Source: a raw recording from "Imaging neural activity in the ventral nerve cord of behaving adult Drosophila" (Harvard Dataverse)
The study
The authors open the dorsal thorax of tethered adult Drosophila to image nerve cord neurons by two-photon microscopy while the fly behaves on an air-supported ball.

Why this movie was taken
It is one of many whole trials collected to assess what DNa01, a pair of descending neurons (line SS00731), does during behaviour; it was not chosen for its content. Left: x-z cross-section of the neck connective cutting the axons; 0.208 µm/px horizontally, vertical is depth (scale unknown, spots elongated by optics). Cyan: GCaMP6s (calcium); red: tdTomato (activity-independent); white: both. Cyan rising relative to red reports calcium; shared shifts or changes suggest tissue motion, which is not corrected. Spots are not individually identified and may include other axons; the fly's left/right is unrecorded. Right: simultaneous infrared side view; yellow is a computed tint on pixels that moved during that frame. Black means missing video (video covers 1.6-245.4 s). 300 frames, 0.821 s apart, 0-245.4 s; each averages two scans, smoothed, with one behaviour snapshot, so steps and walking direction are not resolved. No air puff was detected; no control group.

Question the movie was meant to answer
Does calcium in these axons change over the trial, and how, if at all, does it relate to the fly's movements?

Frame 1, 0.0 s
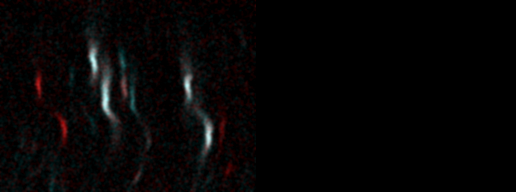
DNa01 descending neurons carry commands from the brain to the nerve cord. Each of the pair sends an axon through the neck connective to motor circuits in the thorax, and other work links their firing to steering during walking. Spikes travelling down an axon open voltage-gated calcium channels, and GCaMP6s brightens as calcium rises, then fades over a second or more, so brief bursts will be blurred together here. tdTomato ignores activity and serves as the reference for movement of the neck tissue. The experiment asks whether the ratio between them changes as the tethered fly moves.

At this moment the connective contains two main groups of profiles with both GCaMP6s and tdTomato, probably axons on its two sides, though which are DNa01 is unknown. Both groups already show clear GCaMP6s signal, but one frame cannot separate resting calcium and expression level from recent firing. Thin profiles beside one group are richer in GCaMP6s, while the outermost are almost purely tdTomato; these may be other axons with unequal expression or low calcium, or non-neuronal tissue. The fly's behaviour is unknown because video has not begun, so this is a starting reference, not a proven resting state.

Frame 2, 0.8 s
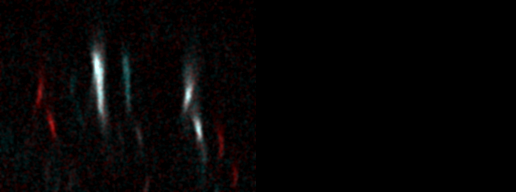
The neck connective is shifting and the axons are being carried with it, with no clear sign yet that their calcium has changed. Within 0.8 s, the stepped, bent profiles on one side line up into a single straight streak, the neighbouring GCaMP6s-rich pair does the same, and the step on the opposite side shrinks. The outermost tdTomato-only profiles also shift, and tdTomato does not respond to activity, so this is tissue movement. The straightened profile looks brighter, but in both markers together, as expected if its signal now overlaps in one place or sits better in the imaging plane.

This refines the earlier note: what looked like several profiles in a group may be one axon, or a tight bundle, displaced partway through the scans. Leg, head or gut movements could pull on the neck, but with video still missing, the cause and the fly's behaviour remain unknown.

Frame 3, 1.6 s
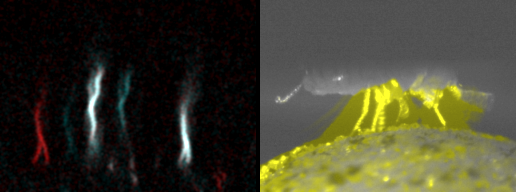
The fly is actively moving its legs on the ball as video begins, and the same period brings strong movement of the neck tissue. Motion marks several legs, the space they sweep through and much of the ball's surface, so the ball is probably turning under walking legs, although one snapshot cannot give direction or exclude other leg movements.

In the connective, the main axons now bend and fork at their deeper ends. The outermost tdTomato-only profile bends and forks too, as expected if the tissue moved while two scans were being combined. The forks are therefore probably one structure caught in two positions, not branching axons. Leg effort may be pulling on the neck, a link this one frame only suggests.

Both main axons keep strong GCaMP6s along with tdTomato, with no convincing rise in their ratio. DNa01 could already have been active before video began, so steady signal during movement does not mean it is silent.

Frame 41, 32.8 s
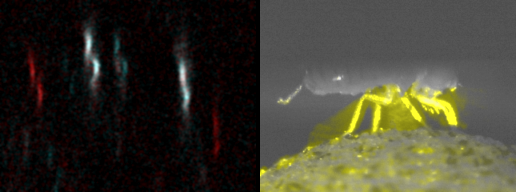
The fly keeps working its legs on the ball throughout this half minute without a pause, and the neck connective keeps being pulled about, while calcium stays high in both DNa01 candidate axons. Legs and ball surface move in every frame, in varying postures that fit repeated stepping. The axon beside the thin GCaMP6s-rich profile eases by about a tenth in its GCaMP6s-to-tdTomato ratio, while its partner dips briefly near 18 s and recovers, so any change is slow and small.

The main axons, their thin neighbours and the outer tdTomato-only profile shift and repeatedly split, at times together, then merge again. This supports the earlier reading that the forks are one structure caught in two positions. At 32.8 s they also sit well shallower than 1.6 s before, as expected from a momentary jolt of the connective rather than a lasting lift. The main axons look somewhat shorter and fainter, but in both markers, which fits displacement better than falling calcium.

One thin profile is GCaMP6s-rich above and tdTomato-rich below, so it may be two neurites stacked in depth.

Steady GCaMP6s could mean tonic firing or simply baseline; without a resting period, these cannot be separated.

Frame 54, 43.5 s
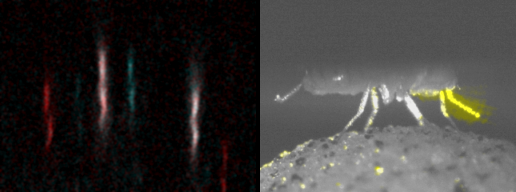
DNa01 calcium has probably fallen as the fly stops walking. Up to 40.2 s the legs and ball move strongly, by 41.9 s ball motion is weakening, and now the ball is nearly still. Most legs stand planted, while a leg at one end of the body, probably a foreleg, still sweeps through the air, perhaps in grooming.

Both main axons turn from GCaMP6s-rich to tdTomato-dominated between 41.9 and 43.5 s. tdTomato stays strong and the thin neighbouring profile remains GCaMP6s-rich, so displacement or a general loss of GCaMP6s signal explains this poorly. A drop within about 1.6 s fits GCaMP6s fading once spiking slows. The axons also straighten, as expected if walking had been pulling on the neck.

This pause suggests the earlier steady signal was sustained activity during walking, rather than baseline. The fall occurs on both sides, so it may track walking in general, but one stop cannot establish the link or its cause.

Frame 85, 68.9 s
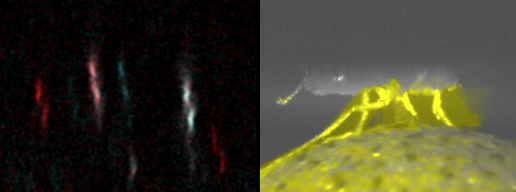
The DNa01 candidate axons now rise and fall with a series of short walking bouts, and in some bouts calcium rises mainly on one side. The stop seen at 43.5 s carries both axons down to a low by about 46 s. Walking resumes at 46.0 s; both are still low at 47.6 s but near balance by 49.3 s, as expected if GCaMP6s needs a second or two to follow renewed firing. They fall again in the next pause, so they are low at 51.7 s, when the legs have only just begun to move.

During the bout from 52.5 to about 57.5 s, the axon opposite the thin GCaMP6s-rich profile becomes strongly GCaMP6s-rich while its partner stays tdTomato-rich throughout. A shorter bout from 61.6 s raises both, and their raised signal at 64.8 s, when a foreleg sweeps the air over planted legs, is already the decay of that bout. At 60.7 s, between these bouts, both are low. At 68.9 s, with walking newly resumed, the same axon leads again.

Neck tissue still shifts, and the duplicated profiles at 55.8 s show it, but displacement should not raise GCaMP6s relative to tdTomato on one side only. One-sided firing would suit a steering command: recordings elsewhere show DNa01 depolarizing before the fly turns to its own side (PMC12279373). Turning cannot be seen here.

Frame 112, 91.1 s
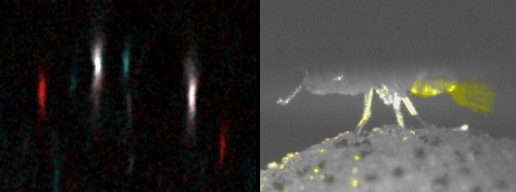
Both DNa01 candidate axons have become active together during a long walking bout, and their calcium is probably starting to fall now that the fly has stopped. Legs and ball move at every moment sampled from 68.9 to 87.0 s. The axon opposite the thin GCaMP6s-rich profile stays high, while its partner, tdTomato-rich at first, gains GCaMP6s by 72.2 s and is clearly GCaMP6s-rich at 83.7 and 87.0 s. The one-sided signal thus gives way to a two-sided one, perhaps because the brain's steering drive changed sides or recruited both neurons.

By 91.1 s the ball is almost still and the visible legs are planted, while an appendage, probably a foreleg, sweeps the air at one end. Both axons show more tdTomato relative to GCaMP6s than at 87.0 s, but remain mixed rather than tdTomato-dominated, which fits lingering calcium signal or continued weaker firing. The profiles also straighten and merge, as at the earlier stop, strengthening the case that walking pulls on the neck. Their brightness in both markers partly reflects this stillness.

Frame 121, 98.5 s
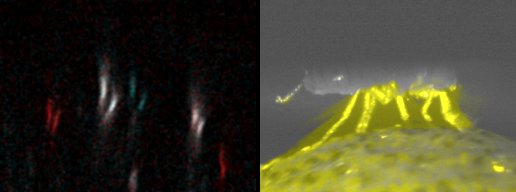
Calcium in the DNa01 candidate axons falls during the pause, then returns one side at a time as walking resumes. At 91.9 s, with the ball still and only a leg near one end sweeping, both main axons become more tdTomato-rich, supporting the suspected fall. They are still so at 93.6 s, when legs and ball have only just begun to move again, too early for renewed firing to have brightened GCaMP6s much.

By 95.2 s the axon opposite the thin GCaMP6s-rich profile becomes GCaMP6s-rich while its partner stays tdTomato-rich, even after more than a second of stepping. By 98.5 s the balance has reversed: the partner has gained GCaMP6s and the first axon has become slightly tdTomato-tinged. Such alternation would suit a steering drive that switches sides, but turning direction is not visible.

At 96.8 s every main profile, including the tdTomato-only ones, appears in two widely separated positions, so the whole connective jumped during vigorous leg movement. That shared shift cannot readily explain opposite ratio changes on the two sides.

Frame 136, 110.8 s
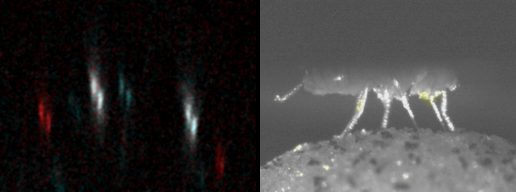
DNa01 calcium stays high on one side while the fly walks, fluctuates on the other, and then outlasts the walking. Legs and ball move throughout from 98.5 to 109.2 s, and the partner axon beside the thin GCaMP6s-rich profile is GCaMP6s-rich from about 99 s. The opposite axon recovers to about balance by 100-101 s, drops to tdTomato-tinged around 103 s, rises and dips once more, and is clearly GCaMP6s-rich by 108.3 s. One side thus receives a steady drive while the other is recruited in pulses a few seconds long, as small steering adjustments might produce, though turning is not visible.

By 110.8 s the ball is still and the visible legs are planted, with only slight motion near the leg bases. The partner's GCaMP6s has eased, but both axons remain well above their tdTomato-dominated state. Because the stop came within the last second, this is probably lingering indicator signal, though continued firing is possible.

At 105.1 s the whole connective is caught in two widely separated positions. The slight steps still visible at 110.8 s mean that neck movement had either only just ended or has a source besides walking.

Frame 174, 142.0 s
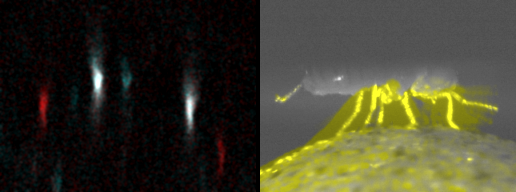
The DNa01 candidate axons settle to low calcium during a real rest, then rise with each of two walking bouts, first on one side and then on both. From 110.8 to 122.3 s the ball is still and the legs are planted, with slight stirring under the head, probably the mouthparts, giving the cleanest resting reference so far. Both main axons decline over about 4-5 s and become tdTomato-dominated, while the thin neighbour stays GCaMP6s-rich. The signal at 110.8 s was therefore probably indicator lingering after the bout.

A short bout from 124.0 to 126.4 s raises only the axon beside the thin profile; its partner stays at resting level throughout. The fly then stands still from 127.3 to 130.5 s, and the raised axon fades. At 131.3 s walking is only just restarting, so both are still tdTomato-rich; at 137.1 s both have risen to about balance and at 142.0 s both are clearly GCaMP6s-rich. Calcium thus follows walking bouts on both sides at some times and on one side at others, which suits a locomotor drive with a steering component, though turning remains unseen.

The axons are split at 137.1 s but nearly straight at 142.0 s despite strong leg movement, so walking does not always visibly displace the neck. Their brightness at 142.0 s may partly reflect that steadiness, but their GCaMP6s-to-tdTomato balance should not.

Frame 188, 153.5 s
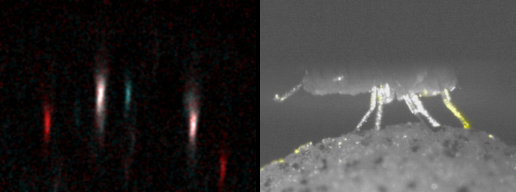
Both DNa01 candidate axons stay active through a sustained two-sided bout, and their calcium then falls as the fly stops walking. From 142.0 to 149.4 s the legs and ball move in every frame. The axon beside the thin profile stays clearly GCaMP6s-rich, while its partner dips to an even balance at 148.6-149.4 s and recovers by 150.2 s, so this was a brief one-sided reduction rather than an early shutdown. By 151.8 s ball motion has weakened and both are near balance; at 153.5 s the ball is almost still, the visible legs are planted and both axons are tdTomato-tinged.

The thin profile remains GCaMP6s-rich at 153.5 s, which argues against a general loss of GCaMP6s signal. The two sides fall together and at similar rates, as in earlier two-sided stops, so the link to walking strengthens. The axons split repeatedly during the bout and are straight once it ends, again suggesting that walking pulls on the neck.

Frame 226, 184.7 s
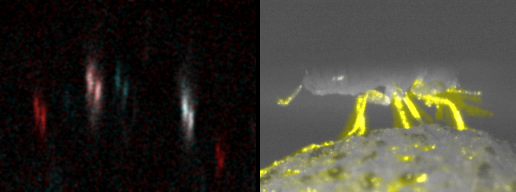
The DNa01 candidate axons reach low calcium during another true rest, then rise with two walking bouts, first more on one side and later on the other. From 153.5 to 165.0 s the ball is still, the legs are planted and only something small stirs under the head, probably the mouthparts. Both main axons are strongly tdTomato-dominated by 158.4 s, so the fall suspected at 153.5 s was real. The profiles double at 160.9 s although no leg moves, so the neck can shift, if rarely, without walking.

By 169.1 s, with vigorous walking, the axon beside the thin profile is clearly GCaMP6s-rich and its partner weaker. The fly then pauses at about 171-172 s and both ease, so the mixed state at 174.0 s, just after stepping resumes, is a trough between bouts. In the second bout the partner rises further and reaches its peak near 178 s.

At 179.7 s the fly is standing, yet the partner is strongly GCaMP6s-rich while the first axon is tdTomato-tinged. The partner is still high at 183.1 s, fading less than half as fast as after the earlier long stops, so it may be firing while the fly stands rather than only showing indicator lag. The imbalance persists at 184.7 s, with legs moving again.

Side-specific drive, perhaps for steering, remains the best guess, although turning is not visible.

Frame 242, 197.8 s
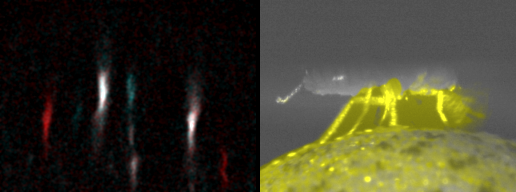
The DNa01 candidate axons complete a full cycle: both sides become active during walking, their calcium falls at a stop, and it recovers as walking resumes. With legs and ball moving strongly, the axon opposite the thin profile is already GCaMP6s-rich at 187.1 s, and the one beside it joins by 188.8 s. Both stay high at 191.2 s, when the legs still sweep but the ball moves less.

By 193.7 s the fly stands almost motionless and both axons are tdTomato-tinged; at 195.3 s tdTomato dominates further. This stepwise decline fits indicator decay after firing slows. By 197.8 s vigorous walking has returned and both axons reach near balance, probably an early rise.

The thin profile stays GCaMP6s-rich throughout, and the outer profile stays purely tdTomato, so the swings are not a general imaging change. Repeated coupling to stops and starts favours drive tied to walking, with side differences laid over it, but cannot show whether DNa01 causes the walking.

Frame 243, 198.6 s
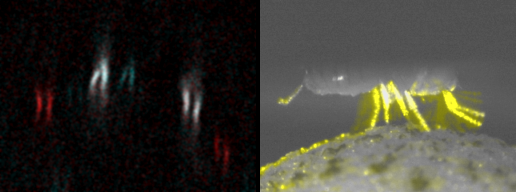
DNa01 calcium is probably still climbing after the fly resumed movement, slightly ahead in the axon beside the thin GCaMP6s-rich profile. That axon shifts from near balance toward GCaMP6s, while its partner loses its tdTomato-rich fringe but stays close to balance. One 0.8 s step is small, but it continues the recovery from the tdTomato-dominated state at 195.3 s, as expected if firing has resumed and calcium is building up.

The legs are still moving and several have swung to new positions, with one at the end of the body reaching into the air, but the ball moves much less than at 197.8 s. The fly may be slowing, or caught between pushes; one snapshot cannot tell.

Every main profile, including both tdTomato-only ones, now appears as two similarly spaced copies and sits shallower, so the whole connective jumped between the two averaged scans. This explains the dimmer axons and the loss of the thin profile's deep portion, but not readily the change in marker balance.

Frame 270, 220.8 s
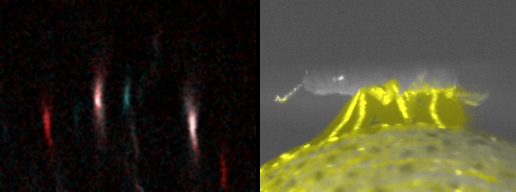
DNa01 calcium goes through another rest-walk-rest cycle on both sides, and is now starting to rise as the fly moves vigorously again. The movement at 198.6 s was the end of a brief bout: from 199.5 to 206.9 s the ball is still, the legs are planted and only something small stirs under the head, probably the mouthparts. Both candidate axons ease to a tdTomato-tinged level and then hold it for about 3 s, nearly twice as high as in the long rests around 120 and 160 s, so rest does not have one fixed calcium level; weak continued firing may sustain it. By 210.1 s, with legs and ball moving strongly, both are clearly GCaMP6s-rich.

At 213.4 s the ball has nearly stopped but limbs at one end still sweep the air. The axon beside the thin profile is already tdTomato-tinged, its partner near balance, and by 216.7 s, at rest, both are tdTomato-dominated. Sweeping limbs without walking therefore did not hold calcium up here, although indicator decay blurs the timing.

At 220.8 s both axons remain tdTomato-tinged, the one opposite the thin profile slightly less so. Walking restarted only about 1.6 s earlier and both have risen steadily since, so this is an early rise. Both are unsplit at 210.1 and 220.8 s during strong movement, so neck displacement is unlikely to produce these ratio changes.

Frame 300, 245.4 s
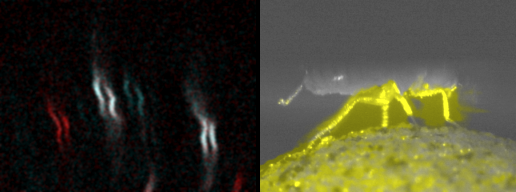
DNa01 calcium dips around a brief pause, then builds on both sides as the fly returns to walking, and the trial ends with both candidate axons active. The legs and ball are still from 224.9 to 227.4 s. The axon opposite the thin profile is tdTomato-tinged at once, while the one beside it starts near balance and fades through the pause, so the two sides shut down at different times. At 229.0 s both are tdTomato-tinged, but walking has only just resumed, and the rise follows over the next seconds.

The axon beside the thin profile reaches balance by 233.1 s and is clearly GCaMP6s-rich by 237.2 s, while its partner lags near balance. A stop of about a second at 242.2 s lowers both slightly; by 245.4 s they have recovered and are nearly matched. The outer profile stays purely tdTomato, and the ratios rise whether the neck profiles are split or single, so displacement is a poor explanation.

Across the trial, calcium falls at stops, and at least one axon rises in every walking bout that starts from standing, about 1-2 s behind the movement. Low calcium on both sides during stepping occurs only in the first 2-3 s of a bout. What varies is the side, which may reflect steering. Without turning data or perturbation, neither steering nor causation is established.

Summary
DNa01 neurons carry commands from the brain through the neck to leg circuits in the nerve cord. Spiking raises axonal calcium and therefore GCaMP6s relative to tdTomato, with a lag of a second or more. Two main axons, one on each side, are the DNa01 candidates. They were GCaMP6s-rich during continuous early walking (1.6-41 s) and became tdTomato-dominated as walking stopped at 43.5 s. About a dozen short walking bouts followed, each raising one or both axons. One axon rose alone at 52.5-57.5 s and led at 68.9 s, and both were high by 83.7-87.0 s. The sides then exchanged dominance (95.2-98.5 s) before both were high at 108.3 s; the other axon rose alone at 124.0-126.4 s. Calcium was lowest in long rests (115.7-122.3 and 158.4-165.0 s) and high on both sides late in walking bouts (142.0, 188.8 and 210.1 s). Both were active at 245.4 s. The connective often jumped during walking, duplicating every profile, and very rarely at rest, but the tdTomato-only profiles never gained GCaMP6s.

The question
The movie largely answers whether calcium changes with movement. The ratio falls on both sides at most stops (43.5, 110.8-114, 153.5, 193.7-195.3 s), and at least one axon rises in every bout that starts from standing. It follows movement by about 1.6 s (correlation 0.79 and 0.70 for the two axons). Both axons are low during stepping only in the first 2-3 s of a bout (47.6, 131.3, 229.0 s), as expected from the indicator's delay. What movement alone does not predict is the side: one axon can stay low through a whole bout while the other is high (52.5-57.5, 124.0-126.4 s), which would suit steering. Recordings elsewhere show DNa01 hyperpolarizing when the fly stops and depolarizing before it turns to that neuron's own side (PMC12279373). Walking direction, axon identity and left/right are unknown here. Whether DNa01 drives walking, follows it or steers it remains unanswered.

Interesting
First, the two sides can separate and exchange dominance within a walking bout (95.2-98.5 s). This may be steering drive. I am confident of the asymmetry, not its meaning. Ball-rotation tracking with faster imaging, then activating one neuron, would test it.

Second, calcium at rest is not one fixed level. After the stop near 179 s, one axon fell less than half as fast as after the long stops, and at 203.6-206.9 s both held a plateau nearly twice as high as in the long rests, with the legs planted. DNa01 may keep firing weakly while the fly stands; the related neuron DNa02 still responds to one-sided odours in a stopped fly, a possible latent steering drive (PMC12279373). Confidence is moderate, since calcium clearance could also vary. Electrical recording during stops would help.

Third, GCaMP6s in the thin profile was as bright in walking as at rest, while it fell by about two fifths in the main axons. It could be another neuron firing tonically, or simply an inactive one with high resting signal and little tdTomato. I am sure of the difference, unsure of the cause. Tracing it anatomically and blocking spikes with tetrodotoxin would separate these.

